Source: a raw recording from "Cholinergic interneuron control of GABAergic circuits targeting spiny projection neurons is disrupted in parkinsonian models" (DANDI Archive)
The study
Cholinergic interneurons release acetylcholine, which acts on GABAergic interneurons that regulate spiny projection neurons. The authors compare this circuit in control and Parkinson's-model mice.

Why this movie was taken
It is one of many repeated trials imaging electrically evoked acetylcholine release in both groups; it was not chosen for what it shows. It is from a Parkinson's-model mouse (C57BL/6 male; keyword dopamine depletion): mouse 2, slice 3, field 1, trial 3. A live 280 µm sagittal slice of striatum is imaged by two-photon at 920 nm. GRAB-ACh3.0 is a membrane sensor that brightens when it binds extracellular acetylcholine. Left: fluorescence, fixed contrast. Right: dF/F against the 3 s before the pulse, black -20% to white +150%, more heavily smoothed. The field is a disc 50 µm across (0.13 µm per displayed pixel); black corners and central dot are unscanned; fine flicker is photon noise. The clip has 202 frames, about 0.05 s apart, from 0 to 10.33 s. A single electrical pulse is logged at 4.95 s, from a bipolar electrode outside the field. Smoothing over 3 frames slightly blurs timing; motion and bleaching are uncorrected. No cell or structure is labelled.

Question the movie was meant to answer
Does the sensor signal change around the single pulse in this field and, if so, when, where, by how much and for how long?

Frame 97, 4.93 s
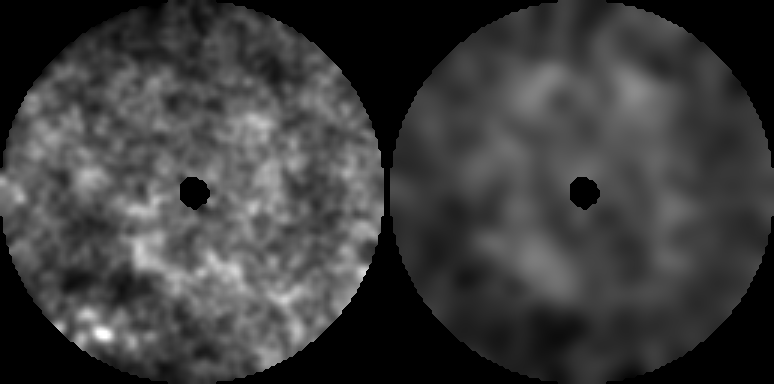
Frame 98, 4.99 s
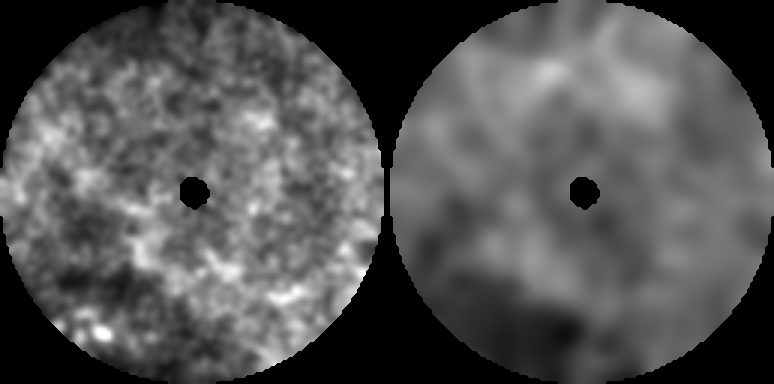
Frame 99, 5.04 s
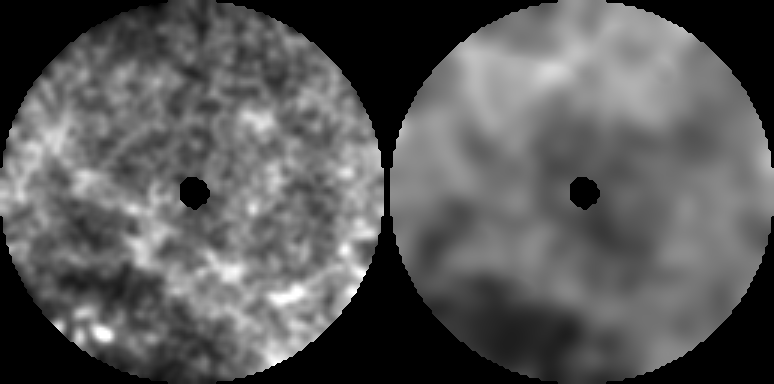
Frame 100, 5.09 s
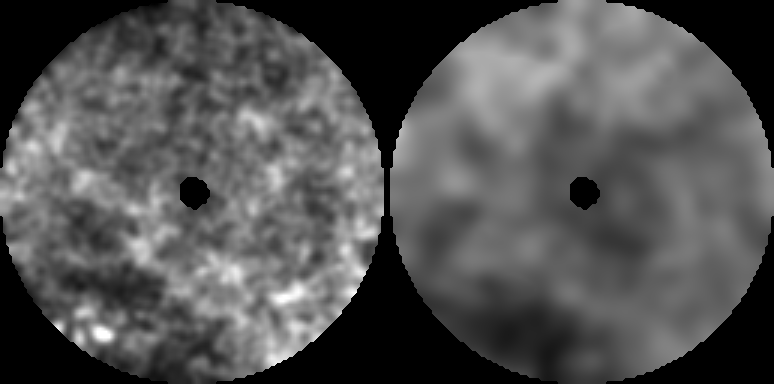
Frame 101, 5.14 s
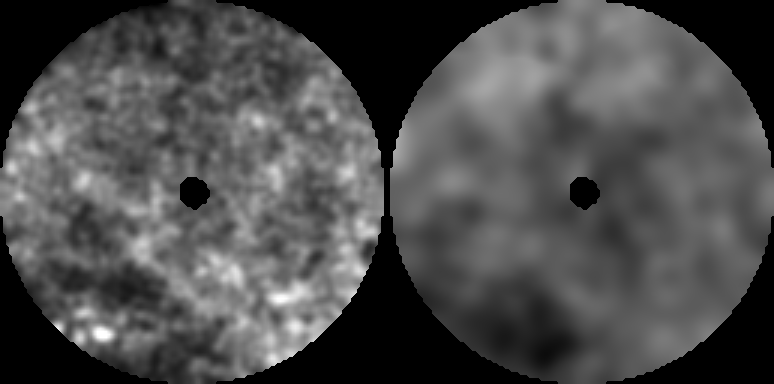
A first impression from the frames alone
Unresponsive strip with normal resting fluorescence and a steep border. Seen: through the peak this strip stays below about 10% dF/F while tissue a few micrometres away reaches tens of percent. The border holds its place and does not fill in during the decay. The notes put its resting fluorescence about as high as elsewhere, so missing photons do not explain it. Known: acetylcholine can diffuse micrometres, and GRAB-ACh3.0 must be at an accessible surface to respond. Inference: the light here comes mostly from autofluorescence or from internal or unresponsive sensor (soma, fibre bundle, damaged cell), or acetylcholine is excluded or destroyed locally. The persistent brightest spot, which does not respond either, fits autofluorescent material beside it. A true acetylcholine-free compartment would be the more novel reading, but is less likely.

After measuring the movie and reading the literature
A bright, grainy patch silent to acetylcholine
In one recording of a mouse brain slice carrying a light-emitting acetylcholine sensor, one cell-sized grainy patch is as bright at rest as its surroundings but shows no detectable flash when acetylcholine is released, most likely because a cell body or other object without responsive surface sensor fills that spot.

The deciding tests cannot be run here: no saturating acetylcholine, second colour, depth series or repeat trial of this field exists among the files. What follows is one patch in one trial.

A single pulse raises acetylcholine across almost the whole field, but one patch at the lower-left rim stays silent. It covers about 79 µm² and peaks at 1.0% against a single-frame SD of 2.4%, while the rest of the field rises 44-58%. Defined on early frames it gives 2.2%, inside its own pre-pulse range; none of 2,229 placements of its shape elsewhere fell below 27.6%. The more smoothed right panel gives 4.3%, about two SD, so a small response remains possible.

Low light is not the reason: the patch rests at or above the field median, while much dimmer tissue rises by 82%. Nor is pigment merely added to a normal response. That would leave the absolute change intact, yet it is at most 12% of the surroundings. Responding neuropil must be missing from the focal volume, or must not see acetylcholine.

The first account needs two corrections. The border is a ramp over about 6 µm. And a belt 2-3.5 µm outside decays late, keeping 89% of its peak when 57% remains elsewhere; slow patches also occur elsewhere, so I do not build on this.

The patch is grainier than 95% of matched placements even away from its bright spot. I infer an object such as a cell body or large process, whose light comes from internal or unresponsive sensor or from pigment (about 75% for the class). Its cell type and the light source are untested, and bleaching was indecisive. A pocket free of acetylcholine is unlikely (6-7%).

Comparison weakens any general claim. None of five other movies has such a large bright silent zone; two, one PD model and one control, have a small one. Bright puncta are poor analogues: 68 of 97 respond less in relative terms, but only 25 of 97 in absolute terms. Nothing ties the patch to disease.

Processing is unlikely to have produced it: the pulse-time shift explains about 2.5 units of 245, and saturated pixels were excluded. Smoothing over 3 frames and in space blurs the border and timing, and a small focus shift could affect the belt.

The passages read of the source paper report amplitudes and kinetics and do not mention such patches. The nearest known result, opened, is autofluorescent granules that shrink sensor signals in young-mouse microglia. What remains new is one local example: here about 4% of the field stays below 10%.

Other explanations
(1) Acetylcholine absent or excluded with working surface sensor present (about 7%). For: absolute dF is low, not merely dF/F; graded, slow belt. Against: no sign of surface sensor; a grainy object fits better; a published model gives acetylcholinesterase a negligible local effect (PMC8878708).
(2) Damaged cell or debris (about 10%). For: bright, grainy, no response. Against: nothing measured; overlaps the favoured class.
(3) Fibre bundle or vessel (about 5%). For: some silent dim zones elsewhere may be these. Against: this zone is bright and grainy.
(4) Motion, focus, saturation or processing artefact (about 3%). Against: shift effect about 2.5 units against 245; saturated pixels excluded; right panel also near-silent. A small uncorrected focus shift is not excluded and could contribute to the belt's slow decay.

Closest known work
Nearest: PMC8973892 (opened, passages): autofluorescent granules, argued to be lipofuscin, in microglia of young mice, in fixed and live slices; in live slices (two-photon, 920 nm for GCaMP6s) they reduce calcium-signal amplitude and should be left out of ROIs. Same: bright non-responding material in a slice lowers a sensor's dF/F. Differs: calcium sensor, identified cells, granules. Left as new: one unidentified bright patch silent also in absolute signal with an acetylcholine sensor; a local example, not a principle.
PMC8878708 (opened, passages): model of short-range, diffusion-dominated striatal acetylcholine; bears on rival 1.
PMC7850973 (opened, passages): spread constants about 0.75-0.88 µm at isolated release sites; no bright silent zone in the passages read.
PMC12711930 and PMC10067636: search abstracts only, not opened; heterogeneous striatal acetylcholine in behaving mice, and lysosomal autofluorescence in mouse brain.

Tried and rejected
Dimness, saturation and lateral motion as the cause: rejected. Plain dilution of a normal response by autofluorescence: rejected, since absolute dF is also low. A true negative response: patches reach only z=-2.4; the post-pulse fall of 3.2% lies below the null minimum of -1.5%, but those null areas still carried residual acetylcholine signal. Bleaching as a test of autofluorescence: inconclusive. Slower decay as a general property of weak tissue: amplitude-decay correlations -0.13 to +0.13, though the weakest bins are slower in several movies. Literature searches found nothing closer.

